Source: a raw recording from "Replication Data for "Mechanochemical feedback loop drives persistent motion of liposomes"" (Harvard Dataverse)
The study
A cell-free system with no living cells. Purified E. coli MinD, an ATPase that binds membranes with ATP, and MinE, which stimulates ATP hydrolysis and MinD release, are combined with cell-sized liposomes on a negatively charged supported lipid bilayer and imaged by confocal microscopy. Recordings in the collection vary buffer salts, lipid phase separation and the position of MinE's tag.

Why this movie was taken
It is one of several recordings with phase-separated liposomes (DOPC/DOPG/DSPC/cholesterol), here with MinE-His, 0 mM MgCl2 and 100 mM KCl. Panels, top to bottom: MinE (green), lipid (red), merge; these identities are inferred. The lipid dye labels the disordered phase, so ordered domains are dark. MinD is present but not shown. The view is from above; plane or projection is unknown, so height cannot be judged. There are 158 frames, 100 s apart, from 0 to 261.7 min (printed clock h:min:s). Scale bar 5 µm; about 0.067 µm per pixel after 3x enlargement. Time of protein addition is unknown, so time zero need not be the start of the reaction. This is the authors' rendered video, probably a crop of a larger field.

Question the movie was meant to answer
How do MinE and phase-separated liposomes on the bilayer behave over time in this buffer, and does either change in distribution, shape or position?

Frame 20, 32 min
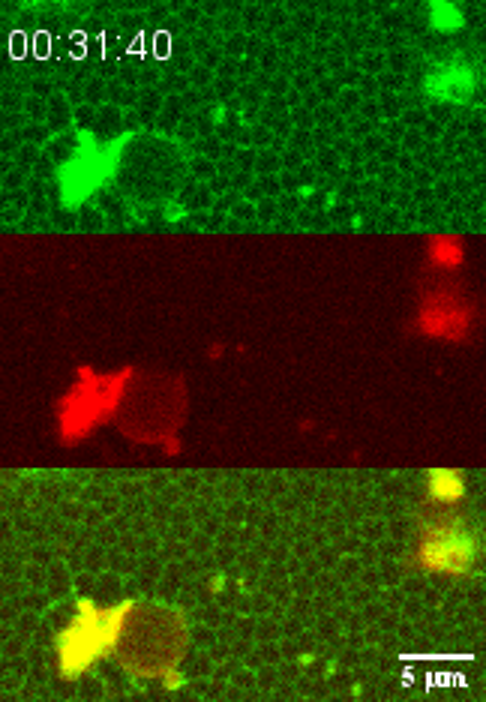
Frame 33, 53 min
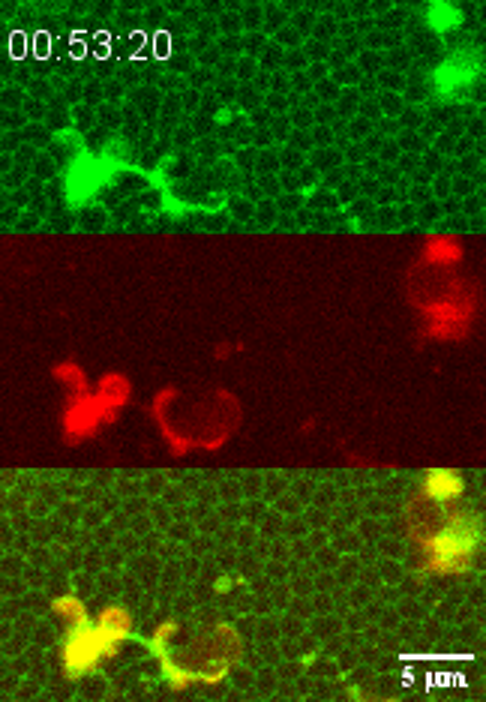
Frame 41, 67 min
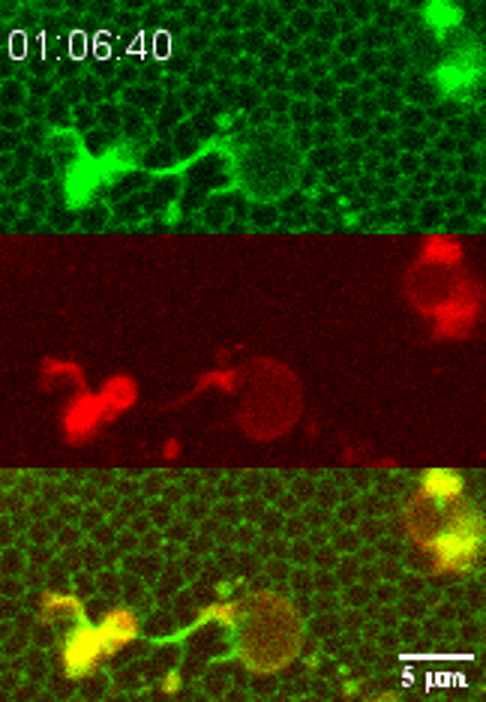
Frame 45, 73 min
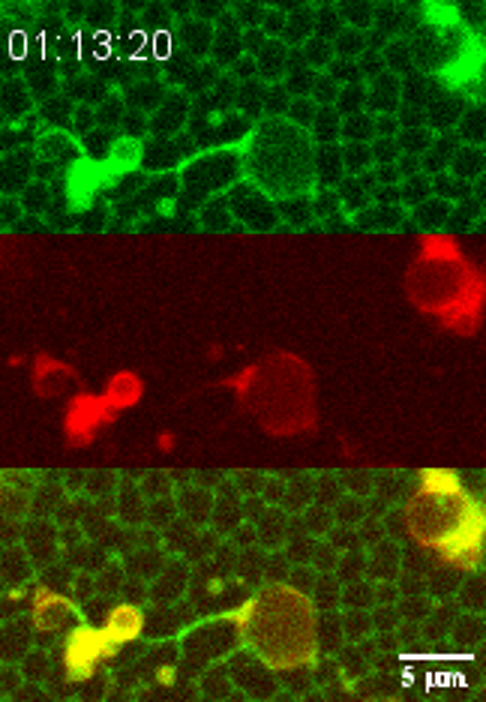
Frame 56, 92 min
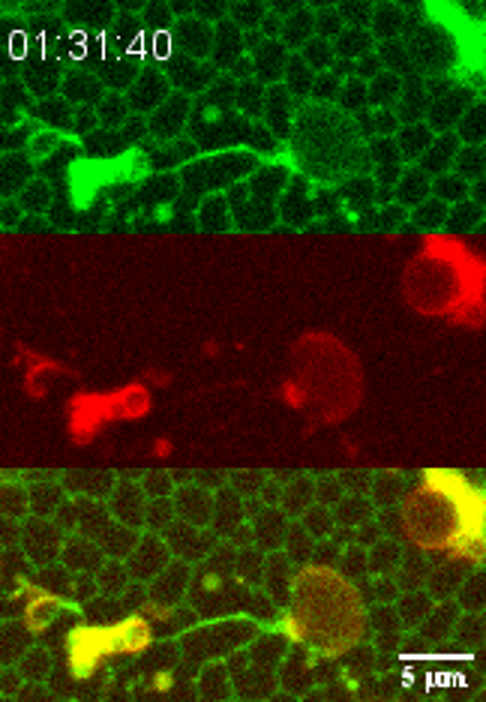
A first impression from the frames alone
MinE compartments empty and the honeycomb then coarsens abruptly after an hour of near-constant spacing. Frames: from 15 to about 62 min the spacing changes little. Compartments then lose MinE, and between 67 and 73 min about 40% of them disappear as spacing rises from about 1.7 to 2.1 µm. The notes record the same timing in other areas of the run. Ordinary gradual coarsening would not predict a delayed, field-wide switch. Inference: a shared variable such as free MinE, MinD, nucleotide or salt crosses a threshold and selects a longer wavelength. A change in detection, focus or handling could explain the darker compartments but not the merging of walls.

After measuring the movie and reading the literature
Protein honeycomb darkens, then abruptly coarsens
In one recording, seen in three separate views of it, a honeycomb of the bacterial protein MinE on an artificial membrane lost about a third of its displayed brightness about an hour in, and minutes later many small compartments vanished, leaving a pattern about 40% wider; why MinE fell is unknown.

What could not be tested comes first. There is no perturbation, acquisition log, MinD channel or solution signal for this run, so the cause is open; and the event after an hour comes from one acquisition.

The event itself is clear. MinE forms a nearly still honeycomb, bright walls around dark compartments. In the main movie, spacing holds at 1.6 um from 40 to 65 min and reaches 2.2-2.3 um by 75 min. Compartment density falls by 24-39% in 3 of 3 crops. Enlarged frames show small compartments vanishing while neighbours grow. A step fits better than smooth growth.

MinE changes first. In 3 of 3 crops its level inside compartments is half-way down at frames 39.4-39.9, while spacing is half-way up at 41.4-42.3, with intervals that do not overlap. Walls and interiors initially darken together. Walls then recover to within 5-10%, while interiors stay 41-50% lower, so the first reader's emptier compartments are right for the end state.

Imaging alone explains this poorly, but not every part is excluded. Noise at a given brightness is unchanged. Focus-linked variation accounts for only 1-2 of 21-25 units, and degraded late frames keep their spacing within 0.1 um. However, lipid objects also dim by 7-19%, against 32-34% for the bilayer. Modest laser loss or less haze could contribute; neither would remove compartments. The plane is unknown, so solution and bilayer signal may be mixed.

Other runs support a link, not a standard delayed switch. In 3739-3, MinE falls by a third over the first 11 min, with MinD little changed, and spacing grows from 1.8 to 2.9 um, again after MinE. In Fig-5, MinE rises and spacing shrinks gradually. The direction is inverse in 3 of 3 acquisitions where both can be measured. Side view 3841 shows no MinE step and cannot give spacing.

Some measurements oppose a simple rule. MinE and spacing are uncorrelated in frames 61-100, and spacing late in the main movie stays well above its early value although MinE partly recovers. A threshold is not shown: MinE rises for 12 min and then itself steps. A chamber disturbance, temperature change or intrinsic chemical shift could each be the trigger.

The dataset record does not mention the event, and the paper could not be opened. Concentration-dependent, slowly changing Min meshes are known, as is ratio-dependent wavelength. What remains new, after limited searching, is the fast change of spacing within a run, with MinE falling first.

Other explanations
1. Imaging change alone - focus, gain or laser (about 6%). For: lipid objects dim by 7-19% in 9 of 9 classes, which laser loss could cause; the noise test cannot see laser power; a small rebound at frames 44-45 coincides with a red dip. Against: bilayer falls 32-34%, about twice as much or more; walls recover within minutes; focus predicts 1-2 of 21-25 units; none of these removes compartments.
2. Chamber disturbance, evaporation, convection or temperature step as trigger (about 50%). For: simultaneous within and across crops; rise, sharp fall, small rebound. Against: no sideways jump. Untested: no log.
3. Intrinsic shift in free MinE, MinD or nucleotide crossing a threshold (about 35%). For: long quiet period; related early change in 3739-3. Against: MinE was rising just before; no independent repeat at this delay; Fig-5 changes gradually.
4. Ordinary gradual coarsening (under 5%). Against: step fit; spacing shrinks late instead of growing.

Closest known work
Nearest: PMC6803595 (passages opened), a review of quasi-stationary Min spots, meshes and labyrinths in open wells, with type dependent on protein concentration and probably ionic strength, usually undergoing 'only subtle and slow changes'. Same: mesh patterns, concentration control. Left as new: a fast change of spacing within a run, with MinE falling first.
PMC9388104 (passages opened): Min patterns change over time as total densities are redistributed. Differs: wedge geometry; chaos, standing and travelling waves.
PMC5473585 (passages opened): wavelength depends on MinE:MinD ratio and MinE membrane binding. Differs: travelling waves, about 10-30 um, separate titrations.
PMC8155659 (passages opened): pattern type depends on MinE-His and MinD concentration. Differs: separate titrations.
PMC7986748 (passages opened): MinDE reshapes vesicles on bilayers in similar salts; no such event in passages read.
PMC6922632 (passages opened): engineered MinE, quasi-stationary patterns; no such event in passages read.

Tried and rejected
Rejected or disfavoured: gradual coarsening; focus as main cause; gain; contrast artefact; sideways jump; spatial front within crops (not resolvable at 100 s). Laser loss is limited, not excluded: the earlier single hand-placed disc (-12%) was replaced by automatic classes (-7 to -19%).
Against the reading: no MinE-spacing correlation in frames 61-100 (rho -0.04); the overall rho of about -0.86 is dominated by the step and autocorrelated; late spacing does not return to its early value at the same MinE level in the main movie; in 3838-6 the compartment step is smaller and broader (density width 2.5 frames); wall half-times (38.5-39.7) are unreliable because walls recover; wall logistic fits failed. One guessed paper id was unrelated.
Projection, rendering and excerpting: plane or projection is unknown, so solution haze can be mixed with bilayer signal and MinE values are display units, not concentrations. A crop cannot create the timing, as three crops agree; the authors' choice of crops means the rest of the field is unseen. Rendering could alter brightness but not remove compartments.

